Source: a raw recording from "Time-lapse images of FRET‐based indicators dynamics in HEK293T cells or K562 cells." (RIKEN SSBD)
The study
Clustered protocadherins are cell-surface adhesion proteins involved in neuronal self-recognition. The collection tests FRET indicators of their binding between cells, comparing original with optimized linkers and matched with mismatched protocadherin pairs.

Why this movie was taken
It is one of several recordings of the matched γB2 pair with original linkers. Two separately transfected live HEK293T populations were mixed and imaged 24 h later: one expresses mouse γB2 with donor mTurquoise2 in EC1, the other γB2 with acceptor Venus in EC5; both lack the intracellular domain. Top, cyan: donor (405 nm excitation). Bottom, yellow: acceptor excited directly at 515 nm, not a FRET channel. Same 27.6 x 7.2 µm field, 0.046 µm per displayed pixel; 60 frames, about 1.05 s apart, 0 to 61.7 s. Between frames 10 (9.5 s) and 11 (10.6 s), a full-power 515 nm pulse was aimed at an undrawn 2.8 µm circle centred 63% from the left and 46% from the top of each panel. Single confocal plane, lightly smoothed, enlarged 3x, fixed contrast per channel, no drift or fading correction; brightest acceptor pixels saturate. Temperature unknown.

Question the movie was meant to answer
Does donor signal at the targeted contact change after the acceptor-bleaching pulse, as a test for FRET between the two cells' proteins?

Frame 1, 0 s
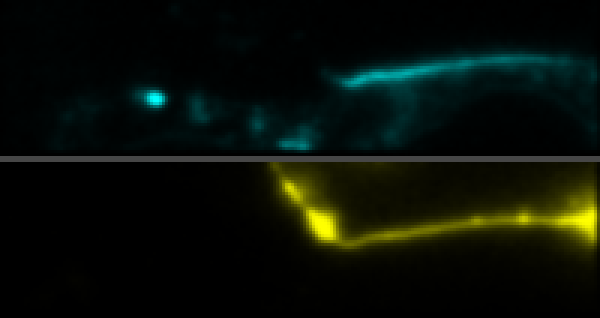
Two living HEK293T cells meet along a shared border, where γB2 protocadherins from opposite membranes can bind. In work on clustered protocadherins, matching isoforms pair head to tail through EC1-EC4, bringing EC1 of one molecule near EC4-EC5 of its partner, while cis contacts help assemble the pairs into a zipper-like lattice. Here the donor on EC1 and the acceptor on EC5 should therefore come close only across the junction. Without the intracellular domain, the proteins report mainly extracellular adhesion.

At baseline, γB2-mTurquoise2 and γB2-Venus follow the same gently curved line, so both proteins are concentrated at this contact, as expected for matched trans binding, although co-localization alone cannot prove it. The donor cell lies below the line, with weak internal signal, probably secretory or endosomal membrane, around a dark area that may be its nucleus; the acceptor cell, with its faint haze, lies above. Venus also forms bright patches beyond the left end of the contact, where donor is scarce, so acceptor accumulation does not require this donor partner.

The coming pulse will bleach Venus on part of the line. If Venus is draining donor energy there, mTurquoise2 should brighten locally; without FRET, it should not.

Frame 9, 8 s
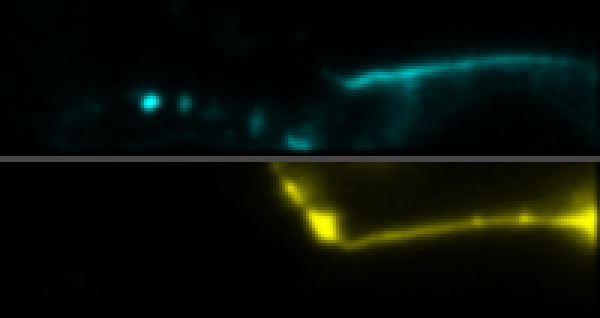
Before the pulse, the junction line holds steady while membrane compartments inside the donor cell keep moving. γB2-mTurquoise2 and γB2-Venus keep the same contour and nearly the same intensity for 8 s, giving the bleach test a stable baseline. The donor is unevenly spread: the stretch to be targeted is already about 1.7 times brighter than the contact farther along, so any later gain must be judged against its own baseline. A steady line suits a cross-linked lattice, but balanced exchange would look the same.

Under that stretch, a diffuse mTurquoise2 strand reaching from the contact into the donor cell gathers into a short stem, nearly 50% brighter by 8 s and without a matching Venus spur. It is probably donor-cell membrane, either a carrier arriving or a tubule drawn inward.

Away from the contact, the brightest compartment creeps about a quarter of a micrometre. Beside it, a diffuse, bent structure thins and separates into parts, leaving a compact spot by 7 s. These are probably endosomes or secretory carriers; the structure may have divided, or another vesicle may have entered the focal plane.

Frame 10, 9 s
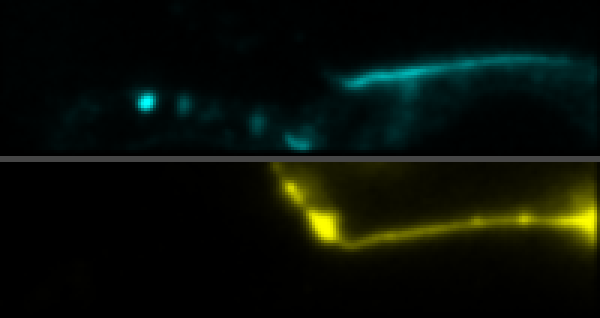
The adhesive contact stays steady through what should be the last baseline frame before the pulse, while the donor cell's γB2 carriers keep moving. γB2-mTurquoise2 and γB2-Venus hold the same line and nearly the same intensity. A local donor rise right after bleaching would therefore stand out from an essentially flat baseline, though no FRET can be judged yet.

Inside the donor cell, the brightest mTurquoise2 compartment shifts about 0.2 µm farther from the contact, while its dimmer neighbour stays almost in place, so the gap between them widens. Since the junction and the neighbouring compartment do not move with it, this is vesicle motion and not drift of the whole cell. The two are probably separate endosomes or carriers by now, whatever their origin. A step this short could be motor-driven transport along a microtubule or jostling in the crowded cytoplasm; one interval cannot separate them.

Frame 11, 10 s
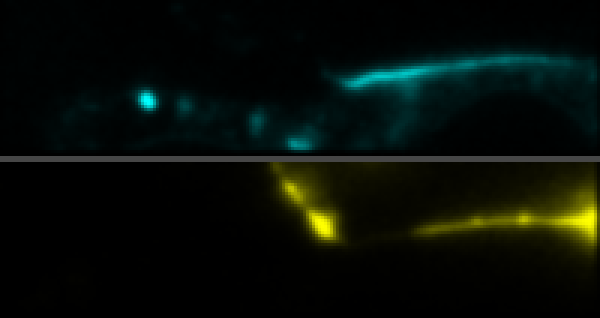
The pulse destroys nearly 90% of the Venus fluorescence on the targeted part of the junction, and γB2-mTurquoise2 brightens by about 14% along roughly the same stretch while the farther contact stays within about 2%. This is the response expected if Venus had been draining donor energy: once the acceptor can no longer absorb, nearby donors release more energy as light. With EC1 and EC5 labelled in separate cells, it supports trans γB2 pairs holding these domains within FRET range, about 10 nm.

The membrane keeps its shape and position, so the Venus gap is bleaching, not separation of the cells or loss of protein. Its distinct inner edge shows that little unbleached γB2-Venus has moved in by this frame.

The edge of the Venus patch just past the contact also loses about a third of its signal, yet almost nothing appears there in the donor channel, so a Venus photoproduct is an unlikely source of the gain. Direct photoactivation is another concern: in other work, yellow light brightened the related donors CFP and Cerulean, CFP by 10-15% [PMC3072413]. The donor stem under the contact, lacking a Venus spur, shows no jump, which argues against it, although the stem sits near the edge of the target.

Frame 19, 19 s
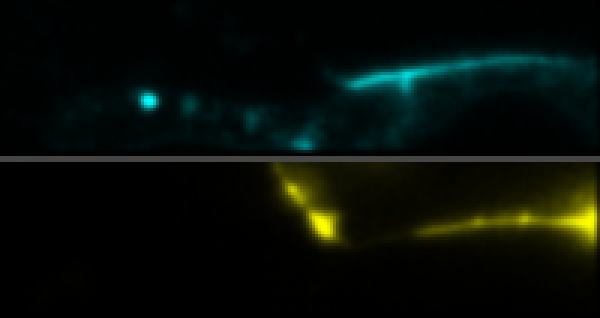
The bleached stretch of junction stays depleted of fluorescent Venus for another 9 s, and its γB2-mTurquoise2 remains about 12% above its own pre-pulse level while the farther contact stays near baseline. This persistence fits donors released from FRET and argues against a momentary focus shift. The faint Venus trace still in the gap, about 13% of the starting signal, was there right after the pulse and hardly grows; the edge facing the unbleached contact stays distinct. γB2-Venus therefore exchanges slowly here, probably because trans and cis contacts hold it in place.

The mTurquoise2-rich stem that was already gathering under this membrane before the pulse keeps brightening at about the same rate, and becomes a distinct short spur by 16-19 s. Its steady growth through the pulse gives no sign that light triggered it. It could be a carrier arriving, membrane being internalized, or a fold entering focus.

The brightest compartment moves back and forth by a few tenths of a micrometre with little net progress, favouring confined jostling over the directed transport considered earlier.

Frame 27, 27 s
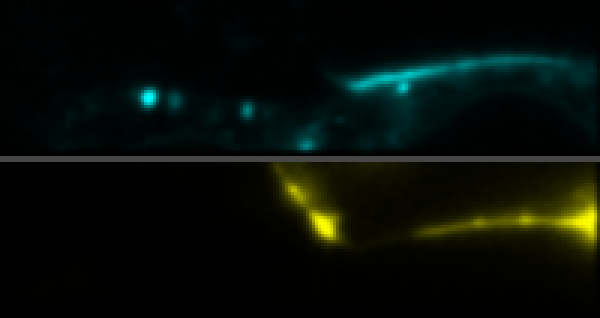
The donor cell's spur of γB2-mTurquoise2 condenses into a compact spot about 0.6 µm inside the junction: its stem to the contact shortens and fades from 22 s, leaving the spot almost separate by 26-27 s. This fits a budding endocytic carrier, but because the spur grew out of a strand that already ran into the cell, a delivered carrier, a tubule tilting out of the plane or a docked vesicle retracting would look similar. Scission is not resolved.

The adhesive lattice itself hardly changes. The Venus gap stays open without measurable refilling, and mTurquoise2 along the bleached line remains roughly 12% above its own baseline. Its peak is slightly lower than at 19 s, which could be donor fading.

Deeper in the donor cell, the dimmer neighbour of the brightest compartment stays nearly still until 24 s, then moves about two thirds of a micrometre toward it over about 2 s. That abrupt run is probably motor-driven. The two remain distinct, so no fusion is visible, while a third compartment tightens from a diffuse patch into a spot.

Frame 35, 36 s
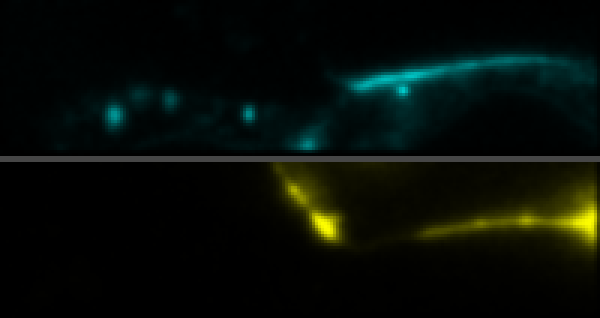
The donor cell's brightest γB2-mTurquoise2 compartment breaks out of its confinement. It creeps away from the junction by about 0.4 µm until 32 s, then accelerates and covers nearly 1 µm between the last two frames. This burst suggests a motor-driven run, so confined jostling described only its earlier phase. By 35 s it has dimmed and has a faint shoulder; at 36 s a weak spot remains near its former position. Membrane may have been pulled off as the compartment moved, or a fainter vesicle hidden in its glare was uncovered. The weak spot does not seem to account for all the lost signal, so a move partly out of focus probably contributes.

The compact spot beneath the junction stays put, arguing against prompt inward transport and fitting a tethered or docked carrier.

About 25 s after the pulse, the Venus gap has not measurably refilled, consistent with slow γB2-Venus exchange. mTurquoise2 on the bleached line is now roughly 10% above its own baseline, so most but not all of the gain remains. With Venus still missing, the decline is not re-formed FRET; fading of the freed donors is a likely reason.

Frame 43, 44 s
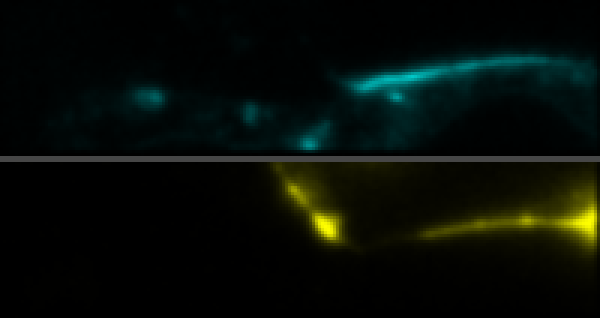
The donor cell's carriers show back-and-forth transport. The fast compartment runs about 1.4 µm farther from the junction by 39 s, then reverses by about 0.6 µm within a second, which suits opposing microtubule motors trading control. It sharpened and brightened at 37-38 s, so its earlier dimming was at least partly focus. It then pauses, fades and is lost by 43-44 s, probably by leaving the focal plane. The dimmer neighbour moves about 0.65 µm in 2 s to the weak spot left behind. Their signals round up into one brighter spot at 42 s but are elongated again by 44 s, so chance overlap or docking fits better than fusion.

Beneath the junction, the compact γB2-mTurquoise2 spot stays put until 41 s, then moves about 0.4 µm inward and sideways. This strengthens the case for a separate carrier released from a tether, though a thin connection could escape detection.

The Venus gap remains unfilled 34 s after the pulse, so lattice exchange is far slower than vesicle traffic. mTurquoise2 on the bleached line keeps slipping, to about 8% above its own baseline.

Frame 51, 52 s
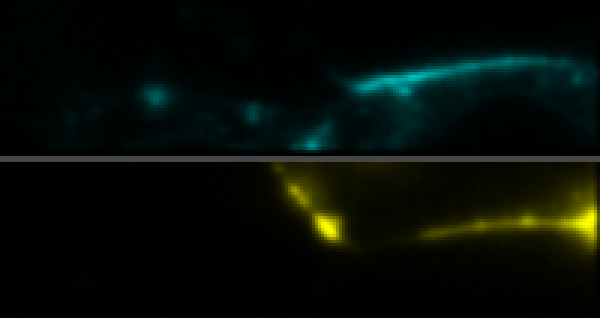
The donor cell's γB2-mTurquoise2 carrier beneath the junction does not continue inward. Between 44 and 48 s it slides about 0.5 µm along the contact and comes about a quarter of a micrometre back toward it, then stays close by, its outline blending partly into the membrane signal by 51-52 s. This weakens the earlier idea of release followed by inward transport. A carrier caught in cortical actin, or membrane still attached by a thin neck, fits better; recycling back to the surface is possible, but no fusion is seen.

Deeper in the cell, the two overlapping compartments shorten again into one rounded spot by 48-49 s and remain so. Fusion is possible, but alignment, or the weaker one leaving focus, would look the same. Another small mTurquoise2 spot sharpens near the far end of the contact from 49 s, probably a vesicle entering the plane.

About 42 s after the pulse, the Venus gap persists, so γB2-Venus exchange remains slow, but the mTurquoise2 gain has shrunk to a few percent over its own baseline. The donor-rich end of the contact beside the target has also dimmed and drawn back by about half a micrometre since the start, so fading, loss of donor-bearing contact or a focus change could all contribute.

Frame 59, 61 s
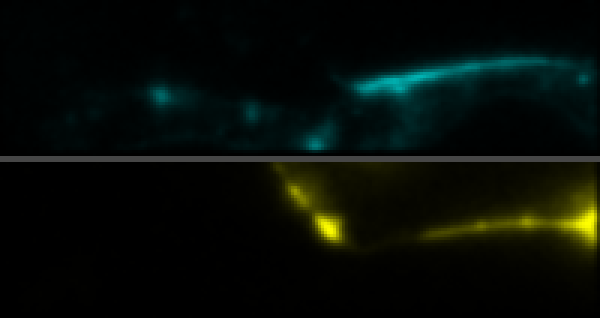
The Venus side of the adhesive lattice ends the recording almost as the pulse left it. About 50 s after bleaching, the gap holds only the faint Venus trace it had just after the pulse, and its inner edge has not advanced into it; edge and neighbouring Venus landmarks slide together by about a quarter of a micrometre. γB2-Venus therefore exchanges very little within a minute. The γB2-mTurquoise2 gain has not lasted as well: peak signal on the bleached line is back near its own baseline. It still outshines the neighbouring contact, but it did so before the pulse.

Deep in the donor cell, the rounded compartment stretches slightly at 53 s. By 55 s a fainter, diffuse mTurquoise2 patch lies nearly 2 µm from it, on the side toward the contact; it edges back and is only a weak shoulder at 61 s. This weakens the case for fusion: the partner may have separated and returned, though another vesicle passing through focus would look similar.

The carrier beneath the junction nearly merges with the membrane signal by 61 s, partly because the membrane itself has bowed about a quarter of a micrometre toward it. A tethered or neck-attached carrier still fits; recycling is possible, but fusion is unresolved.

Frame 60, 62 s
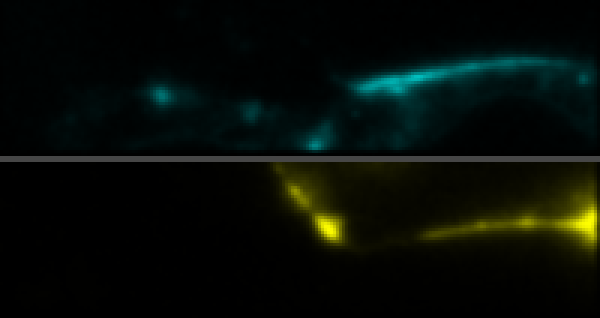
The system does not visibly change over this last second. Venus stays depleted along the targeted junction about 51 s after the pulse, while γB2-mTurquoise2 there is close to its own pre-pulse level. The carrier under the membrane is still joined to its signal, so its fusion remains unresolved. Deeper in the donor cell, one small compartment looks slightly dimmer and more diffuse, a change within frame-to-frame flicker.

The movie's answer is therefore yes: donor signal rose at once by about 14% at the bleached contact, as expected if Venus on the partner cell's γB2 had been quenching it, then drifted back over the minute. Since Venus did not return, the loss is not re-formed FRET; donor fading, the receding contact end and focus are likelier. The unfilled Venus gap is the direct evidence for slow exchange, and only for the acceptor protein. A mismatched pair and a donor-only contact given the same pulse would test whether binding, not light acting on the donor, causes the gain.

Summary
Two HEK293T cells hold a shared junction where γB2-mTurquoise2 and γB2-Venus follow the same line. In other work, matched protocadherins bind head to tail through EC1-EC4 across such contacts [PMC5106212], with cis contacts building larger arrays; here that should bring the labelled EC1 and EC5 close together.

From 0 to 9.5 s the junction line is steady. By 10.6 s the pulse has removed nearly 90% of Venus fluorescence from the targeted stretch, and mTurquoise2 there has brightened by about 14%, as expected when donors lose their energy acceptor. The Venus gap lasts to 62 s without measurable refilling, so exchangeable γB2-Venus moves in very slowly. The donor gain declines, to roughly 10% by 36 s and a few percent by 52 s, while the donor-rich contact end draws back and dims.

The donor cell's γB2-bearing compartments stay active. A stem under the targeted membrane is already gathering before the pulse, becomes a spur by 16-19 s, condenses into a spot by 27 s, shifts at 41-48 s and nearly blends into the membrane signal by 61 s. Deeper, a compartment makes fast, reversing runs at 34-40 s, probably motor-driven, and is then lost from view.

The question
Yes, donor signal changes: mTurquoise2 rises at the targeted contact between 9.5 and 10.6 s, along roughly the stretch that lost Venus, while the farther contact stays within about 2%. The gain is clear at 19, 27 and 36 s but small or absent by the end. Being brighter than the neighbouring contact proves nothing by itself, because the target was already about 1.7 times brighter before the pulse. FRET between matched trans pairs is the best explanation. A Venus photoproduct is unlikely, since Venus bleached just past the contact left almost no donor-channel signal. Light acting directly on the donor is harder to exclude: yellow light brightens CFP by 10-15% in other work [PMC3072413]. Yet the donor stem, lacking a Venus spur, did not jump at the pulse, and three companion recordings with optimized linkers rose by about 28-48% where Venus was most bleached, against 12-17% in three with original linkers, a linker dependence that photoactivation alone would not give. The 10.6 s frame is the cleanest evidence. FRET efficiency was not measured, and one contact cannot show isoform specificity.

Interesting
1. γB2-Venus does not measurably refill the gap in 51 s, though it lacks its intracellular domain. Extracellular trans and cis contacts may be enough to hold it; in γB4, removing this domain even produced ordered zigzag arrays at contacts [PMC11830823]. Slow refilling is well supported; the cause is not. Compare full-length and truncated proteins at contacts and on free membrane, and trans- or cis-binding mutants.

2. The donor cell forms a γB2 carrier under the bleached stretch. Its stem grows at a similar rate before and after the pulse, so a light-triggered origin is unlikely, and it never leaves the cortex for long. It could be stalled endocytosis, recycling, an arriving carrier or a membrane fold. Confidence is low from one event. Test with a surface-accessible pH-sensitive tag, a membrane dye and dynamin inhibition.

3. γB2-Venus keeps bright patches beyond the junction's end, where donor is scarce. They may be cis clusters, contacts with another Venus cell, or folded membrane. The donor-poor accumulation is clear, its identity uncertain. Test with z-stacks, a membrane dye, isolated Venus cells and cis-interface mutants.

